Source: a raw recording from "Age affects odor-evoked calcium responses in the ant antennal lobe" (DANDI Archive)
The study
The authors image odour-evoked calcium signals across the antennal lobe of living clonal raider ants (Ooceraea biroi) and ask whether odour coding differs between two-week-old, nurse-like ants and two-month-old, forager-like ants. Stimuli are five general odorants and two alarm pheromones, at 3% or 48% in paraffin oil, plus the solvent.

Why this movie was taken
It is one of many recordings in that collection, not chosen for what it shows, and may be uneventful. A 15-day-old worker (line B; ie1-DsRed, ObirOrco-QF2, 15xQUAS-GCaMP6s) is given 3% isopropanol, a general odorant, triggered from 2.4 to 7.4 s. GCaMP6s reports calcium in axons of Orco-positive olfactory sensory neurons in the glomeruli. Two-photon, right antennal lobe; up is lateral, right is anterior, though the picture may be rotated or mirrored. Top row: mean of 4 planes 25-70 µm deep; bottom row: 85-130 µm. Left: fluorescence, contrast set separately per row. Right: dF/F against the first 3 volumes (dark grey no change, brighter a rise, black a fall). 40 volumes, 1.21 s apart, 0 to 47.18 s; 0.385 µm per pixel. Only 8 of 33 planes are used, so some glomeruli are missed. Planes are aligned in x and y only: depth shifts can cause flicker or lobe-wide mottling, bleaching slow dimming.

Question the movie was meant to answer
Does calcium in the glomeruli change around the isopropanol stimulus, and if so where, when and for how long?

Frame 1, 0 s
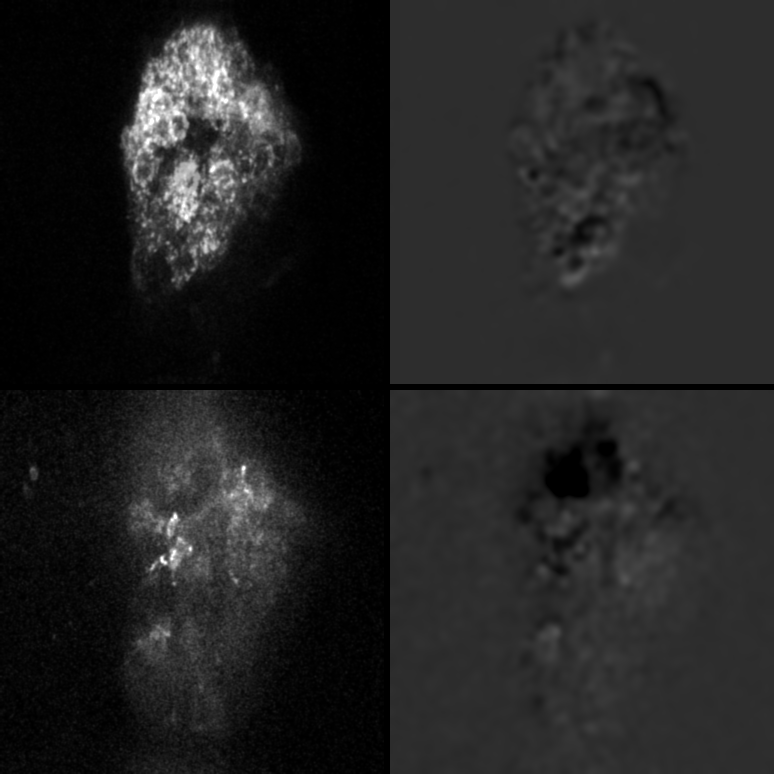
The antennal lobe is the ant's first olfactory relay. Sensory neurons in the antenna send axons here, and from other insect work, axons carrying the same odorant receptor generally converge on one glomerulus, where they drive projection neurons and local interneurons. GCaMP6s sits only in the Orco-positive sensory axons, so this movie reads the lobe's input, not its output. If isopropanol opens some Orco-receptor channels, spikes should carry calcium into those terminals and brighten their glomeruli. At 3%, perhaps only a few will respond, or none among the planes sampled.

The odour is still 2.4 s away, and the axons show resting GCaMP6s fluorescence. In the shallow planes they pack the lobe with glomeruli, several with bright rims around dimmer cores, surrounding a central gap that is probably axon-poor. Deeper, the signal is weaker and hazier, with a few bright strands that look like axon bundles or dense terminals.

The lobe may not be steady, though. A lateral deep cluster sits well below its own baseline. That baseline averages this volume with the next two, the last of which begins at the odour trigger, so the dark value alone cannot say whether the cluster brightens before or with the odour. Spontaneous activity could do this, as could a depth shift, which the finer shallow mottling also suggests.

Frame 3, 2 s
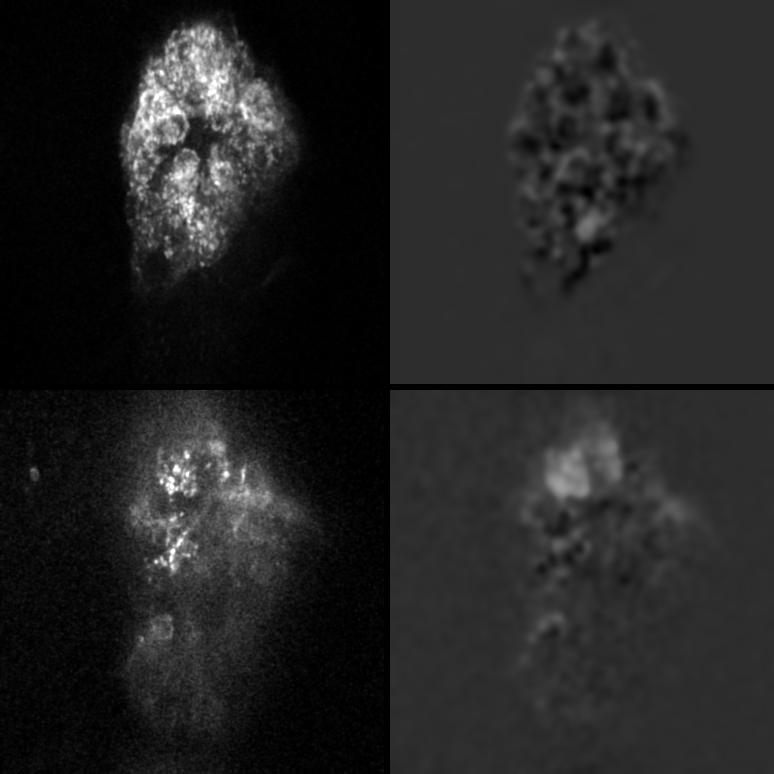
Two neighbouring deep lateral glomeruli now carry much more GCaMP6s signal, but the whole lobe has probably shifted in depth, so this is not yet clean evidence of calcium entry. Their terminals go from haze at the start to faint points a second later, then a compact cluster of bright puncta, as expected of densely packed axon endings. Spiking could fill them with calcium, but a shift could equally bring brighter terminals into the sampled planes.

A shift has independent support: shallow glomeruli change their outlines abruptly in the same volume, the deep strands rearrange, and a medial glomerulus gains a ring-like rim, with rises and falls intermixed across the lobe.

Timing argues against odour as well. This third baseline volume falls at 2.42 s, right at the trigger. The small earlier gain preceded it, while the larger step may straddle it, though odour usually needs time to reach the antenna. Whether the glomeruli stay bright while their neighbours settle will help separate activity from motion.

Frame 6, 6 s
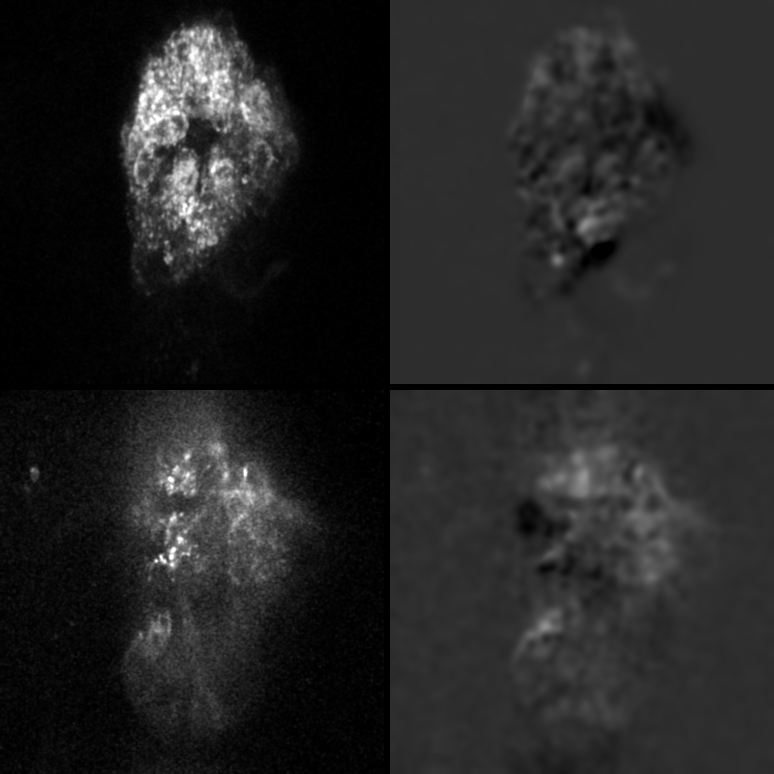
Deep anterior axons and the medial ring gain GCaMP6s signal while isopropanol is being delivered, the first rise here with timing an odour could explain. From 3.6 to 6 s the ring holds about 20% above its baseline and the anterior axons climb from about 9 to 20%, with weaker gain across the deep medial lobe. Odour-driven calcium entry could build up in this way. A second isopropanol recording from this ant shows the same deep regions brightening over the same seconds, which favours a weak response over chance flicker.

It is not secure, because the lobe is still moving in depth. At 6 s the anterior gain comes with new outlines and strands, shallow glomeruli show different rims around a clearer central gap, and a medial rise lies against a sharp fall, as when tissue slides through the planes. The ant could also move when it smells the odour.

The lateral deep pair behaves differently: it dims at 3.6 s, recovers at 4.8 s, then fades and changes outline by 6 s. A steady odour drive would more likely build or hold, so motion is the likelier cause there, and the hazy first volume in the pair's baseline inflates every later gain. A posterior deep patch darkens meanwhile.

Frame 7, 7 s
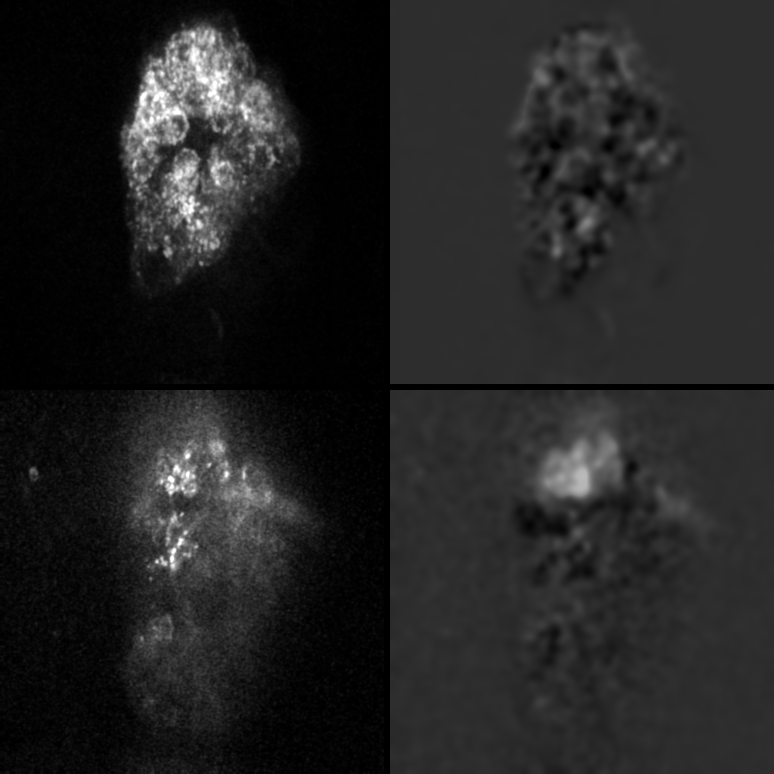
The lobe shifts again in the volume at about 7.3 s, just before the odour trigger ends, and a deep lateral glomerulus brightens with it, so this is an ambiguous candidate for isopropanol-driven calcium entry. The posterior member of the pair gains most and its anterior neighbour only a little. Its bright puncta stay in roughly the same place, as expected if spikes load calcium into terminals already in view, but the step at 2.4 s, which also came with a depth shift, raised the pair almost as far.

The earlier candidates end here. The deep anterior glomeruli and medial ring lose their gains within one volume, with outlines fading to haze. So fast and broad a loss is hard to get from slow GCaMP6s decay alone, so motion probably contributes. It does not rule out a response, though: in the second isopropanol recording from this ant the anterior gain also falls sharply in this volume, and the ring fades over two.

The lobe has not settled. Shallow glomeruli still show mixed rises and falls, and the dark patch beside the lateral group persists. The pair's low first baseline volume also inflates the gain. A slow decline after odour offset would strengthen the case for a response there.

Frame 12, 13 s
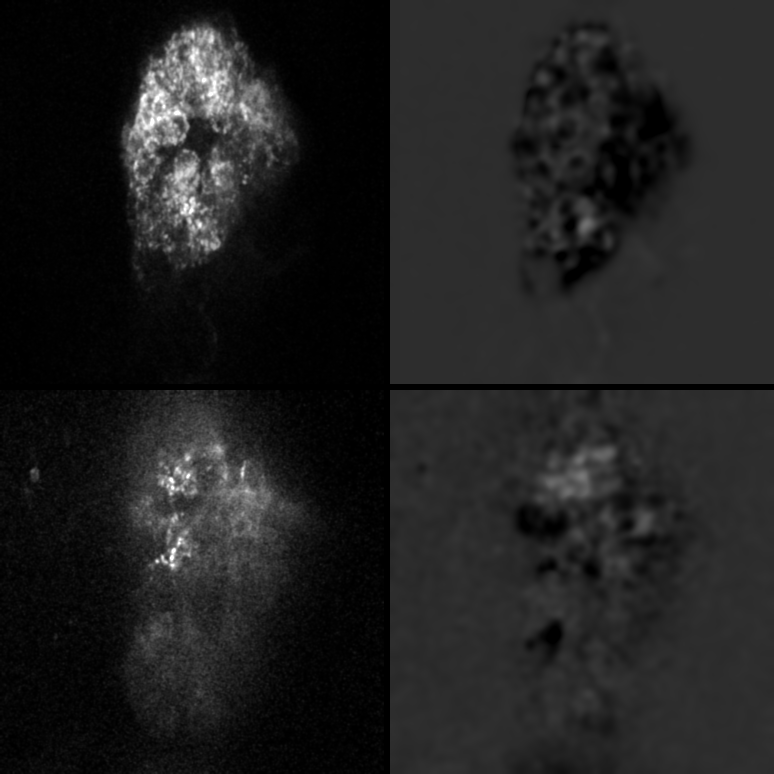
The deep lateral glomeruli hold their GCaMP6s gain past odour offset and then decline, a course that isopropanol-driven calcium entry could produce but that motion could also end. Their gain peaks near 8.5 s, dips slightly at 9.7 s, is strong again at 10.9 s, and fades over the next two volumes to a weak, patchy remainder. Lingering odour or residual terminal calcium, together with slow GCaMP6s decay, could produce such a tail.

Neighbours offer a rough control: deep anterior glomeruli and the medial ring brighten at 9.7 s and lose it one volume later, probably from motion, while the lateral group largely holds.

The decline is less clean. By 12-13 s the shallow anterior edge darkens and draws in, the deep medial ring dissolves into haze, and the shallow pattern drifts back toward its state in the first second, when the lateral pair was dim. The lobe is therefore probably sliding back through depth. Inhibition of the darkened axons is possible, but changing outlines favour motion. The calcium decay time cannot be read reliably here, and the decline does not by itself support an odour response.

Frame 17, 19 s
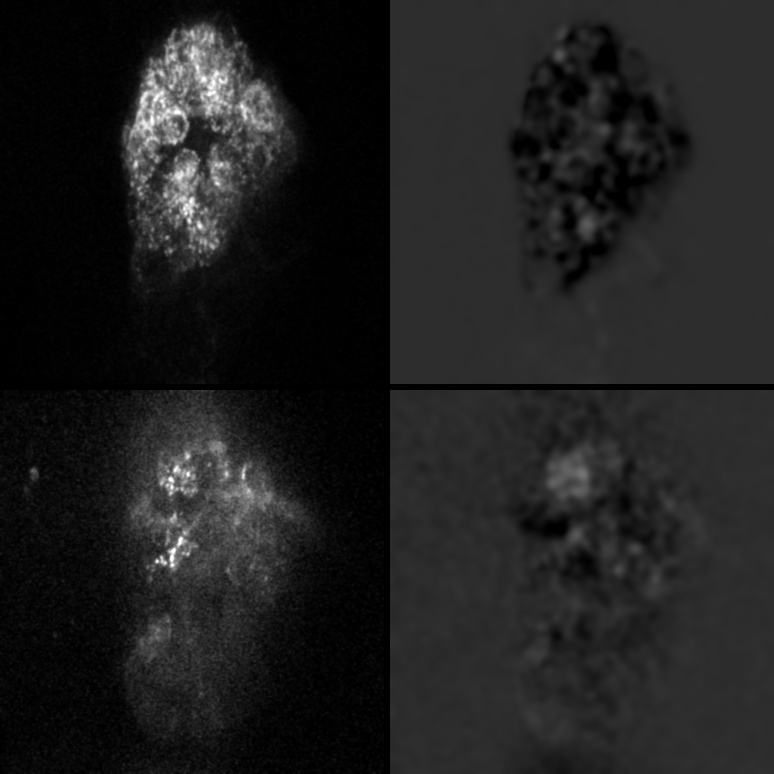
The deep lateral glomeruli have mostly stopped declining and keep a modest GCaMP6s gain almost 12 s after odour offset, so this remainder is probably not all calcium from the stimulus. It changes little from 13 to 16 s, then the anterior-lateral part weakens while a compact posterior glomerulus holds through 19 s. Sustained firing or lingering odour could maintain it, but the low first baseline volume, or a lasting depth offset, would also leave such a floor. Any isopropanol response in this pair is better judged by the earlier peak above this floor.

Meanwhile the deep medial ring emerges from haze, and its dark patch returns to about baseline by 18-19 s, probably as tissue slides back into the planes. A shallow anterior glomerulus likewise regains a clear rim. Deep anterior gains at 18 s largely fade by 19 s, so they look like flicker. Shallow axons remain mostly below baseline, where motion and bleaching are likelier than broad inhibition.

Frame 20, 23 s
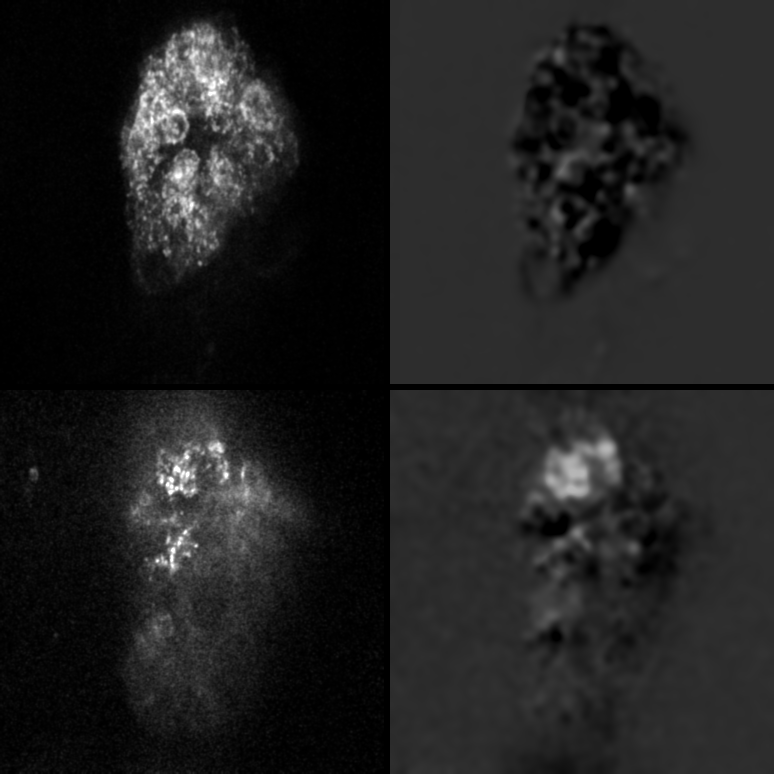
The deep lateral glomeruli brighten again without a new odour pulse, so a rise in this pair is not by itself evidence for isopropanol. Their GCaMP6s gain jumps within one volume at about 20.6 s, some 13 s after the trigger ended, and grows through 23 s. The compact posterior glomerulus and the anterior arc rise together, their puncta sharpening largely in place.

Spontaneous bursting in these axons could reload the terminals with calcium, and the two may share input or fluctuate together. A depth shift looks more likely: the shallow pattern moves away from its starting state in the same volume and keeps drifting. Deep anterior axons gain signal with the pair at 21 s, then drop below baseline by 23 s, while the medial ring fades and a dark spot forms beside it. In the shallow planes, a medial patch flips from gain to loss by 22 s and faint new outlines appear at the lobe's medial edge.

An odour-locked response in this pair would need to exceed these unprompted swings.

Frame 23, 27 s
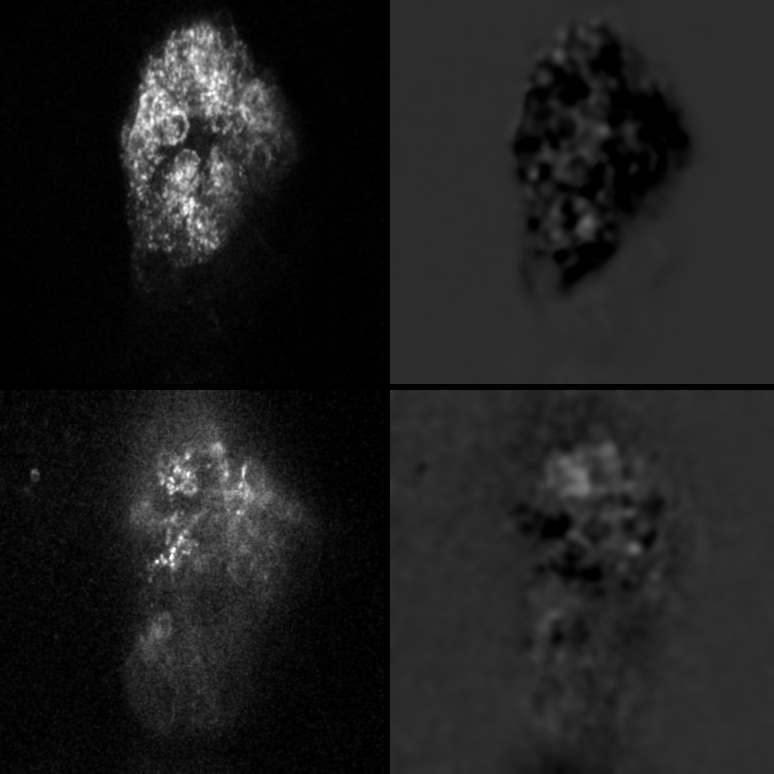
The lobe probably slides through depth again, and the deep lateral glomeruli lose most of their gain with it, so their second brightening looks more like motion than a spontaneous burst. Both lateral glomeruli stay bright through 24 s and peak near 25 s, then fall together to a modest remainder within one volume, faster than their two-volume fade at 12-13 s. A fall this steep is hard to get from calcium clearance and slow GCaMP6s decay alone.

Other axons shift at the same moment. The shallow anterior glomeruli lose their crisp rims and darken, while the deep anterior axons, well below baseline at 25 s, recover and show a sharper strand. Fine processes beside the medial lobe, visible at 24-25 s, almost vanish, and the deep medial dark spot lightens.

A similar shallow anterior retreat accompanied the 12-13 s decline, so both falls probably share this cause. A small calcium signal could still be hidden beneath the movement.

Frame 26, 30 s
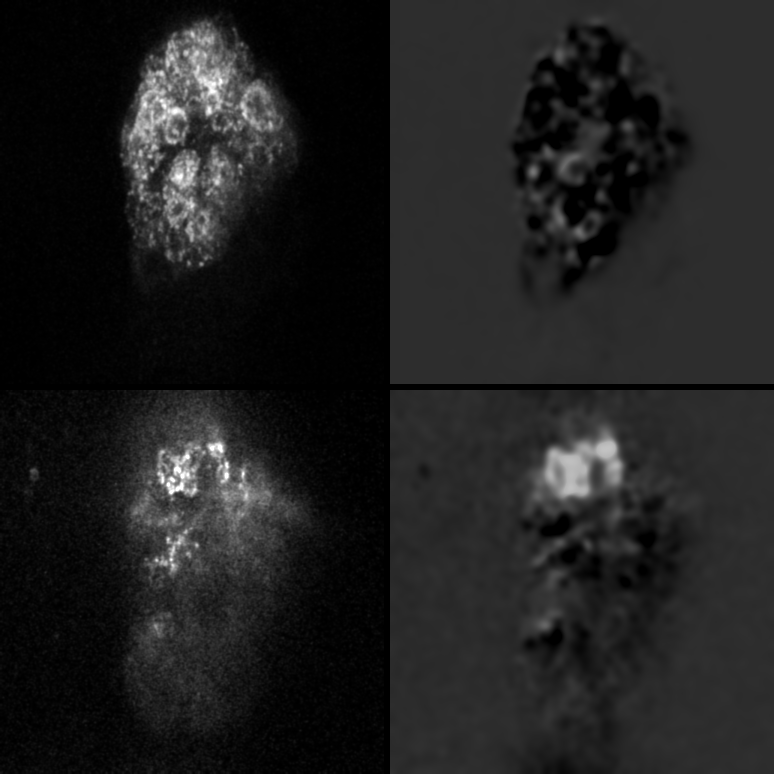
The deep lateral glomeruli brighten for a third time, more than 20 s after the odour trigger ended, and the lobe again appears to move with them. Both jump within one volume at about 27.8 s, hold at 29 s and are slightly stronger at 30 s, with their gain concentrated in rims and dense puncta. So abrupt a reversal of the loss at 27 s fits the same terminals moving out of the sampled depths and back.

Other axons support this. A shallow anterior glomerulus progressively regains its crisp rim, and small medial rings emerge from the mottling, while deep anterior strands fade and the medial ring again gives way to a dark spot. Shallow anterior rims and lateral gain also faded together at 27 s.

Recurrent spontaneous bursting in the lateral axons remains possible, since these two stand out far above their neighbours, but it would not explain the changing outlines elsewhere. Either way, brightening of this pair is not specific to isopropanol.

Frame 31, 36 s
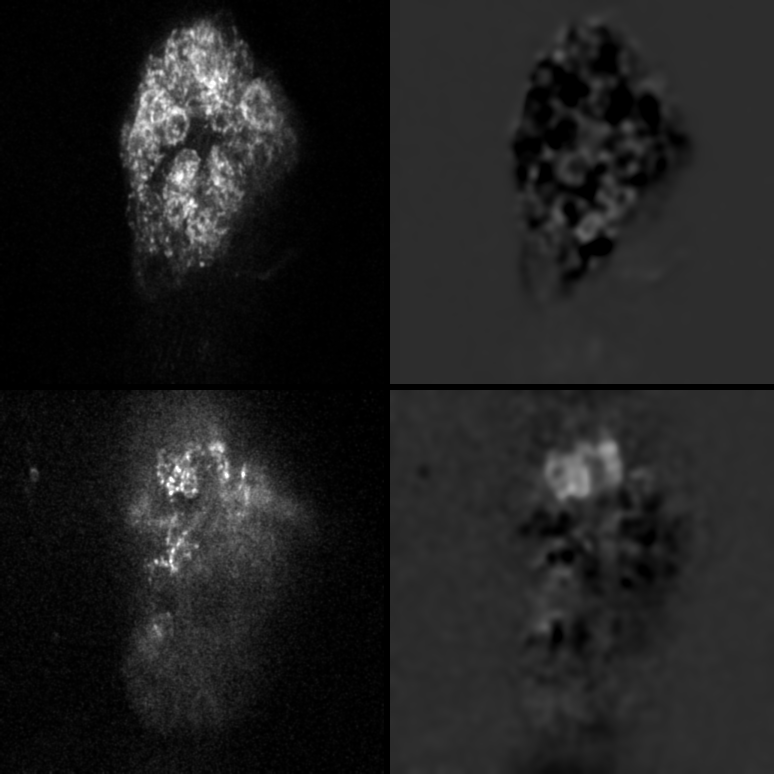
The deep lateral glomeruli lose their third brightening in steps, and the lobe's depth seems to change with each one. Their GCaMP6s gain stays high through 31 s, slips at 33 s, is clearly lower by 34 s, recovers slightly at 35 s and is weaker again at 36 s, still well above their neighbours. Their puncta stay roughly in place, so the terminals dim without leaving the sampled planes altogether, which calcium clearance could also explain.

The shallow glomeruli keep the same schedule, however: their pattern returns part-way to its starting state by 34 s, backs off at 35 s and returns a little at 36 s, each time in step with the pair. Small medial rings blur into a brighter mass around 34 s, and a fine process reappears beside the medial lobe. Calcium clearance in two glomeruli would not redraw outlines elsewhere, so motion remains the simplest account.

Other deep axons do not simply mirror the pair. Deep anterior axons darken at 33-34 s and partly recover by 36 s, while the lateral pair stays reduced, so the lobe may tilt or deform, or spontaneous activity may add to the movement. So late a change says little about isopropanol.

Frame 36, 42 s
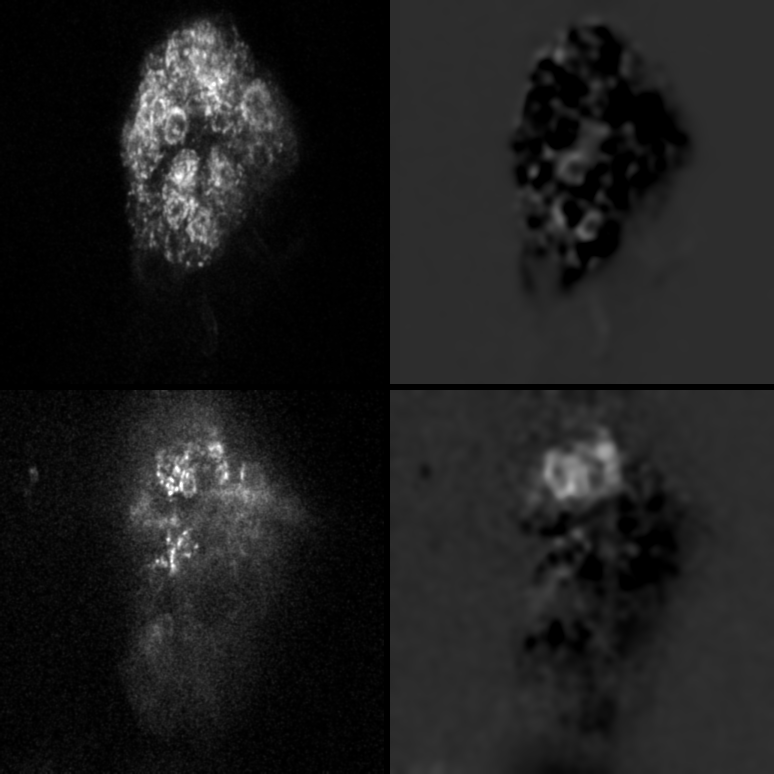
The lobe probably swings towards its baseline depth and away again, and the deep lateral glomeruli fall and rise with it, more than 30 s after odour offset. Their GCaMP6s gain edges up at 38 s, weakens to a low at 40 s, then recovers within one volume at 41 s and holds through 42 s.

Other axons change at the same times. The deep anterior terminals darken strongly at 38 s, lighten at 39-40 s and darken again by 42 s, while shallow gains and losses are also mildest at 40 s. Presynaptic inhibition could in principle darken neighbours as the lateral pair brightens, but two shallow medial glomeruli gain crisp rims by 42 s, and one fine medial process gives way to another, which favours motion.

The pair never returns to baseline, consistent with a lasting depth offset or a low baseline, though sustained spontaneous activity remains possible.

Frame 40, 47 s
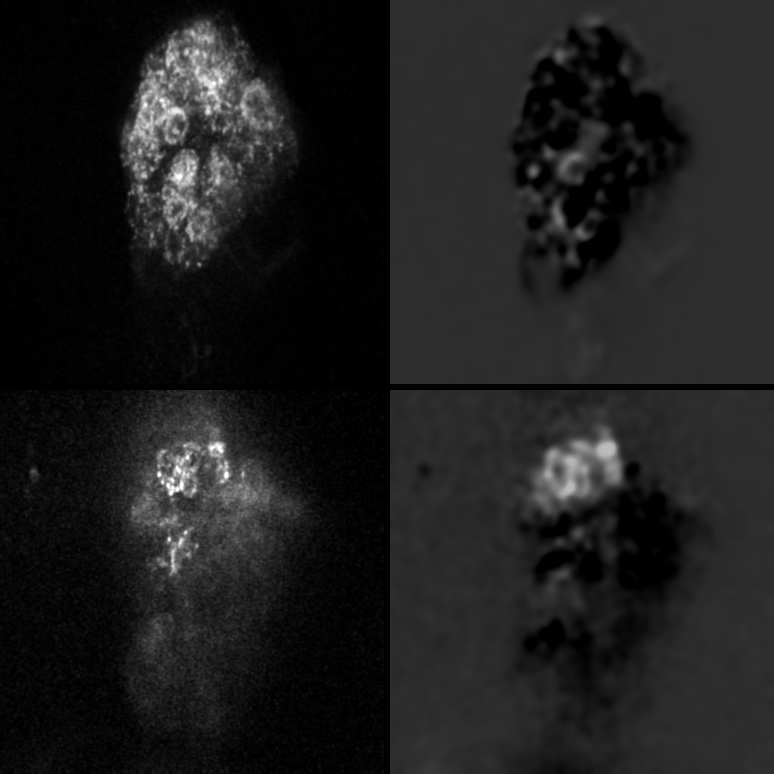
The deep lateral glomeruli hold a high GCaMP6s gain until the recording ends, nearly 40 s after odour offset, so their brightness as such does not mark isopropanol. Lingering odour is an unlikely explanation after the repeated rises and falls. A lasting depth offset from the low baseline is the likeliest cause, since the pair has brightened and dimmed with the shallow pattern throughout, though sustained firing may add to it.

The pair now separates from its neighbours: deep anterior axons darken at 44-45 s, recover substantially at 46 s and darken again at 47 s, while the lateral gain and the shallow pattern barely change. A one-volume flicker is fast for GCaMP6s, and a softening shallow medial rim and changing fine processes still point to motion, perhaps a tilt or uneven deformation. Activity in the anterior axons cannot be excluded.

Weak odour candidates remain. The deep anterior axons and medial ring had their most sustained gain above their slow decline at 3.6-6 s, during the odour, as they did in this ant's second isopropanol recording. The lateral pair at about 6-11 s was also somewhat brighter than its later dependence on depth predicts. Neither is secure while the lobe moves.

